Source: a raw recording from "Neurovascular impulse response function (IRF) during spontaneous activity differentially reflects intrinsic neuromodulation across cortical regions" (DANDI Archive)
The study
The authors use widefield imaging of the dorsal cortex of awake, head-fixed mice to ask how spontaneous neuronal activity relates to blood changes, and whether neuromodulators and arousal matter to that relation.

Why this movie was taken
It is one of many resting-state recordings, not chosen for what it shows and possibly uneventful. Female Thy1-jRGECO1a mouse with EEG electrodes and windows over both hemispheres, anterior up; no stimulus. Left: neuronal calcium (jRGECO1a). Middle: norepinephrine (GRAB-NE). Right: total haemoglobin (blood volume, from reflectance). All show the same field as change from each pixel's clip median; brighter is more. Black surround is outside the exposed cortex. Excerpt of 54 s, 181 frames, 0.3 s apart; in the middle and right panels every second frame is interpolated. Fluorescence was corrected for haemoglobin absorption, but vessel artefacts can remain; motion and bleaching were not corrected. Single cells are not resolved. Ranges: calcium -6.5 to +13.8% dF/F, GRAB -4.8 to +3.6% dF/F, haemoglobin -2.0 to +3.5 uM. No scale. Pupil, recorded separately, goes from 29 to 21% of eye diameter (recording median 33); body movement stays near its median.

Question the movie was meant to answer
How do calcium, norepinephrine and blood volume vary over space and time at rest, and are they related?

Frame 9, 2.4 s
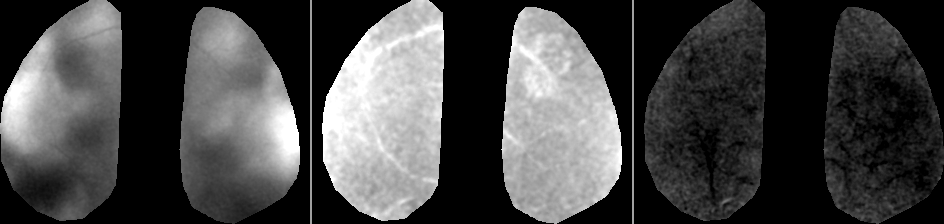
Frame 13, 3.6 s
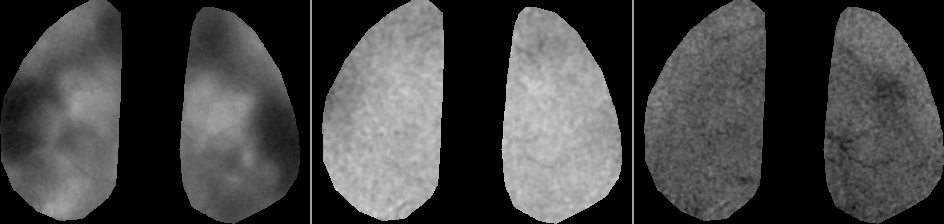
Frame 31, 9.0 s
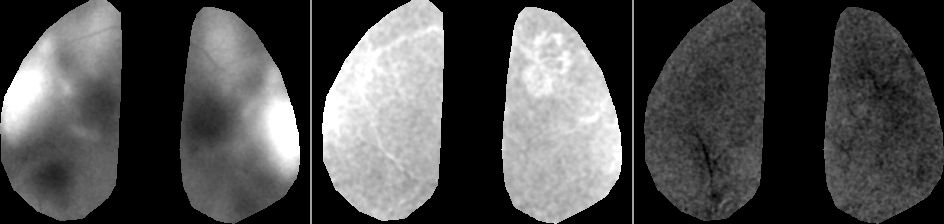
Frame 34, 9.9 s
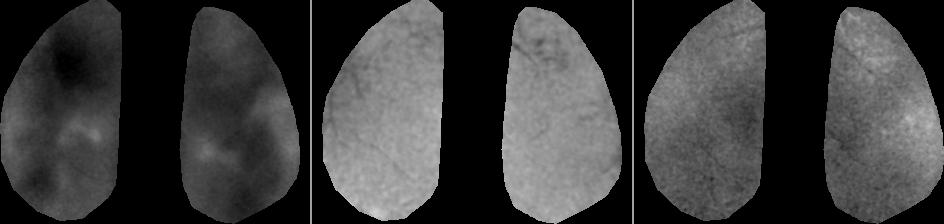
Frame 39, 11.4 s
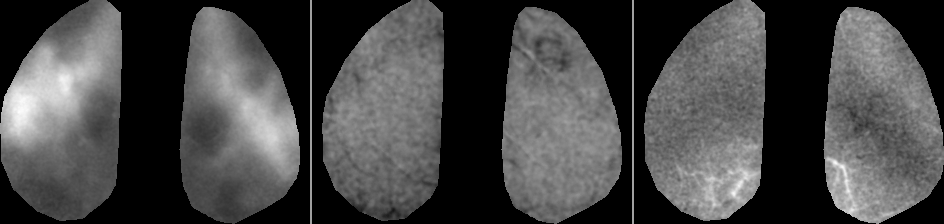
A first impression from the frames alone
The 'lateral volley' looks like two different networks: an anterior site that fires with medial frontal cortex, and a posterior site that fires without it. Seen: bursts at 2.4, 9.0, 16.8, 33.3 and 44.1 s centre on a more anterior lateral patch in both hemispheres, with a separate medial frontal patch also raised. At 30.6, 43.2 and 52.8 s the hot spot lies clearly further back, and frontal cortex is quiet or only weakly raised. The cortex moves from the posterior site (43.2 s) to the anterior-plus-frontal site (44.1 s) within a second. Established: mouse somatosensory subfields connect with different motor and frontal partners. Inference: the notes pooled these sites, and the variable blood response to lateral volleys may partly reflect which site fired. Anterior bursts at 33.3 s gave little dilation, while the 47.7 s burst, which sits between the two sites, gave a clear rise.

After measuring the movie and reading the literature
Front-side bursts pair with frontal cortex
In resting mice, bursts at different places along the side of the brain are linked to slightly different frontal spots, as known wiring predicts; two separate networks are neither shown nor excluded, and burst place did not consistently change the blood response.

Lateral cortex in this still mouse fires brief bursts in both hemispheres, and the reader saw their positions correctly: all eight named bursts fall in the stated order, anterior rows 84-98 and posterior 126-143 on the left, mirrored on the right. Activity does pass from back to front at 43-44 s.

Whether these are two networks is not settled. Against it, burst positions prefer one Gaussian in 5 of 6 hemisphere-recordings, several narrowly. For it, anterior bursts carry frontal activity above chance in 3 of 6 hemispheres and posterior bursts in 0 of 6. The strict claim, frontal quiet for posterior bursts, fits 1 of the 3 named: at 30.6 and 43.2 s a frontal spot is strongly active, nearer the midline. Because some frontal pixel exceeds z=1 in 60-75% of frames, those two frames alone prove little.

The more general finding is position dependence. Moving a seed backward along lateral cortex moves its frontal partner medially, mirrored in the two hemispheres, in 5 of 5 recordings from 4 mice, although the link becomes weak at the back. Individual bursts follow this beyond time-shift chance in 5 of 6 hemispheres, p=0.053 in the sixth. The anterior-posterior component is significant in only 2 of 6. Two fixed spatial patterns reproduce the shift in 5 of 6, so optical scatter and smoothing could turn two patches into an apparent gradient. Rigid motion cannot explain opposite shifts left and right.

Published work supports topography: stimulation and tracing show a mirror-reflected somatosensory-to-motor map with the same indicator (PMC11469677), and spontaneous barrel-motor pairing is in print. What is left is a short spontaneous example. Axonal cause and area names are inferred, without atlas registration.

The blood-volume idea is not supported consistently. The left hemisphere of this movie does show larger rises for posterior bursts in one burst set (rho 0.31, p=0.029), and calcium-to-haemoglobin slope rises backward in both hemispheres. But position is unrelated to the rise in the other 5 of 6, the slope gradient reverses in mouse 335, and the pre-burst level is the stronger predictor in 6 of 6, partly by regression to the mean. The anterior burst at 9.0 s gave a large rise. A null residual analysis cannot test regional gain.

The source paper could not be found; its record does not describe this. Verdict: real site differences, best read as known sensory-to-frontal topography, with the two-network form open.

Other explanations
1. Two discrete networks, anterior with and posterior without frontal cortex (about 30% in a soft form, below 10% as strictly stated). For: anterior bursts above chance in 3 of 6 and posterior in 0 of 6; two fixed patterns reproduce the shift. Against: no consistent clusters (two preferred in 1 of 6), smooth strip correlation (rows 12 px apart 0.78-0.96; smoothing and scatter would also do this), 2 of 3 named posterior bursts have frontal activity.
2. Site decides the blood response (about 10%). For: calcium-to-haemoglobin slope rises backward in main L, 0.019 to 0.054, and main R, 0.066 to 0.126; in the broader burst set main L haemoglobin rise correlates with position, rho 0.31, p=0.029, uncorrected; frontal co-activation vs rise, main R, rho -0.44, p=0.026, uncorrected. Against: position vs rise is null in the other 5 of 6 hemispheres (|rho| below 0.05, p>0.8), and in a stricter set of main bursts (L 0.15, p=0.40; R 0.35, p=0.08); the slope gradient reverses in mouse 335 and is near zero or irregular in other5. Pre-burst level predicts the rise in 6 of 6 (rho -0.47 to -0.79), partly regression to the mean. FIR residuals are null in 6 of 6, but that fit is local and would absorb a regional gain difference, so it is no test of gain.
3. Artefact or processing (about 5%). Smoothing, optical scatter and the 0.3 s sampling can blur two patches into a gradient and hide brief sequences; global regression is not needed; mirror-opposite shifts exclude rigid image motion. Median subtraction cannot create position dependence. The 54 s excerpts limit power.

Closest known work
Nearest: PMC11469677 (opened in passages; eLife 2024). Optogenetic stimulation with widefield jRGECO1a in awake mice plus axon tracing: more lateral somatosensory sites drive more anterior motor cortex, a mirror-reflected map about half the size. Same: indicator and a position-dependent sensory-to-frontal map. Differs: driven, not spontaneous; mediolateral axis across whisker areas, against an anterior-posterior lateral strip with mainly mediolateral frontal shift here. Left as new: only that individual spontaneous bursts in 54 s show it.
PMC5328594 (opened in passages): spiking in barrel cortex maps onto barrel and motor cortex of both hemispheres. Differs: no burst-position analysis seen.
PMC4909937 (opened in passages): barrel and hindlimb seeds give separate motor islands.
PMC5648115 (opened in passages): canonical calcium seed maps; no such gradient seen.
PMC3928052 (Mohajerani 2013) and PMC6596702 (Vanni 2017) could not be opened; likely closer spontaneous precedents, unread.

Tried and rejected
My first reading, that posterior bursts generally recruit frontal cortex and that the map is continuous, was too strong: posterior frontal activity exceeds chance in 0 of 6 hemispheres, and two fixed patterns reproduce the shift in 5 of 6. First burst detector included visual and frontal events at strip edges (even so, one Gaussian was preferred in both hemispheres). Propagation direction by lagged correlation: weak. The 47.7 s burst: frame 160 peaks at y=124 and frame 161 at y=89, so it is a posterior-to-anterior pair, not a site between. 33.3 s gave no local rise (-0.2 L, -0.5 R uM), as the reader said, and 47.7-48.0 s gave 0.4/0.9, but anterior 9.0 s gave 1.2/2.2.

